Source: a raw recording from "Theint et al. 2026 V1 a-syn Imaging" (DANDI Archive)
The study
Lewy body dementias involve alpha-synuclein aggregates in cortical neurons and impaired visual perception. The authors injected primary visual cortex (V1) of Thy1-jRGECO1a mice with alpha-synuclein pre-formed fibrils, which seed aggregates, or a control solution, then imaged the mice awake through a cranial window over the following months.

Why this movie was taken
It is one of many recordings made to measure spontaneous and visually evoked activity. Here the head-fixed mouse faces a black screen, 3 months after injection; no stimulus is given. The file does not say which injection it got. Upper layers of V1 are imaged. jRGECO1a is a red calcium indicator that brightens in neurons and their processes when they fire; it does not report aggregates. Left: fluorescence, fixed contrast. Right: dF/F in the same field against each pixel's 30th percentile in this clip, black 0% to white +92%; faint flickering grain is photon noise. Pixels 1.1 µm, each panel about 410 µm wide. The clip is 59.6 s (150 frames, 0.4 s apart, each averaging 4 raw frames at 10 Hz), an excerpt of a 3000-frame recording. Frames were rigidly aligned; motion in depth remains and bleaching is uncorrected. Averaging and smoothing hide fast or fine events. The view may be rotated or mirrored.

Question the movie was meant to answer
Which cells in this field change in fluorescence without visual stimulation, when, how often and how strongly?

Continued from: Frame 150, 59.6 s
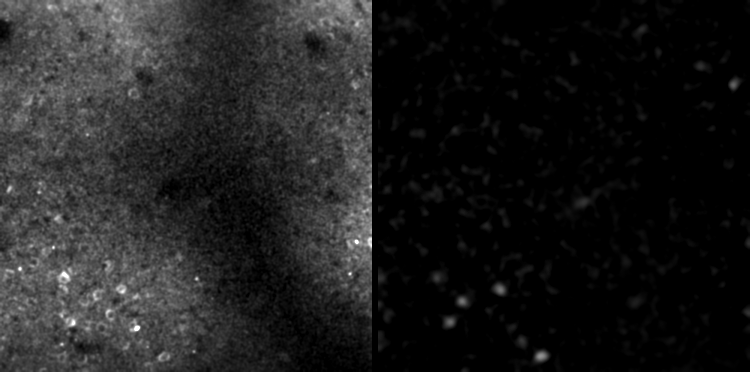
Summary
Pyramidal neurons in upper V1 fire even without visual stimulation, probably through recurrent cortical, thalamic and arousal-related input. Spikes admit calcium, jRGECO1a brightens, and the signal falls within a few hundred milliseconds as calcium is cleared. Here, small and changing groups of neurons took turns against a mostly quiet network. Co-activation peaked at 4.8 s, then in a dense bout at 17.2 to 18.0 s. The largest event built from 19.2 s to a field-wide peak at 20.8 s, when diffuse dF/F averaged 18%, and ended by 22.0 s. Smaller groups fired at 26.0 to 26.8, 32.0, 34.0, 38.8 to 39.2, 44.0 to 44.8, 46.4 and 55.6 s. Near-silence came at 1.6, 11.6 to 12.0, 13.6 to 14.0, 23.2, 27.2, 32.8 and 49.6 s. Fine puncta and dark unlabelled profiles kept their contrast through most of these changes, so large depth shifts did not cause them; small movements remain possible, most clearly at 38.4 to 38.8 s.

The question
The movie answers this in large part. About 65 sites, somata and perhaps some processes, rise at least 50% above their surroundings, in about 130 events. Events usually last 0.4 to 2 s, with a median of 0.8 s. About half of these sites do so once and half repeat, some four or five times. Clear repeaters are the ring at the cluster's lower shadow side (26.8, 32.0, 34.0, 42.8, 44.4 s), the shadow-margin neuron (44.4, 46.4, 52.4, 55.6 s) and the lateral-edge neuron across the shadow (4.8, 12.4, 17.6 s). Strength runs from barely above noise to the +92% display ceiling, so the largest events are underestimated.

Graded declines and plateaus, as at 17.6 to 18.8, 19.6 to 21.2 and 44.0 to 45.6 s, are the best evidence of sustained firing. Abrupt losses do not count against firing, because the half-decay in this kind of mouse is 0.11 to 0.18 s (PMC6181368). Touching cells, cells under the vessel shadow and true rates still need traces from the full recording at its original speed.

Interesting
1. Several tiny bright puncta and one compact bright cluster soma persist from 0.0 to 59.6 s, with little dF/F. The puncta are probably lysosomal indicator, which forms bright, less responsive spots in V1 neurons expressing jRGECO1a (PMC4846379) and also occurs in Thy1-jRGECO1a lines (PMC6181368); lipofuscin is an alternative. The soma could be unhealthy or rich in indicator. Persistence is clear, identity is not. Spectral imaging and lysosomal and aggregate staining would test this.

2. Some neurons fire repeatedly while bright neighbours stay quiet, even when they touch: at 38.4 s a compact cell was at the ceiling beside a much weaker ring neuron that had burst at 34.0 s. This could reflect stable differences in excitability or input. Confidence is good for a few cells and low for the population. Tracking the same cells across the 3000 frames and later sessions would test it.

3. Diffuse dF/F rises with the number of active somata, yet single cells reach the ceiling when it is minimal (26.4, 32.4, 37.6, 50.4 s). The diffuse signal probably reports shared dendritic and axonal input, and its source is unseen. Running alone may not explain it, since in darkness V1 excitatory neurons responded little to locomotion in other work (PMC5030095). Simultaneous running and pupil records, plus a calcium-insensitive reference fluorophore, would distinguish these.

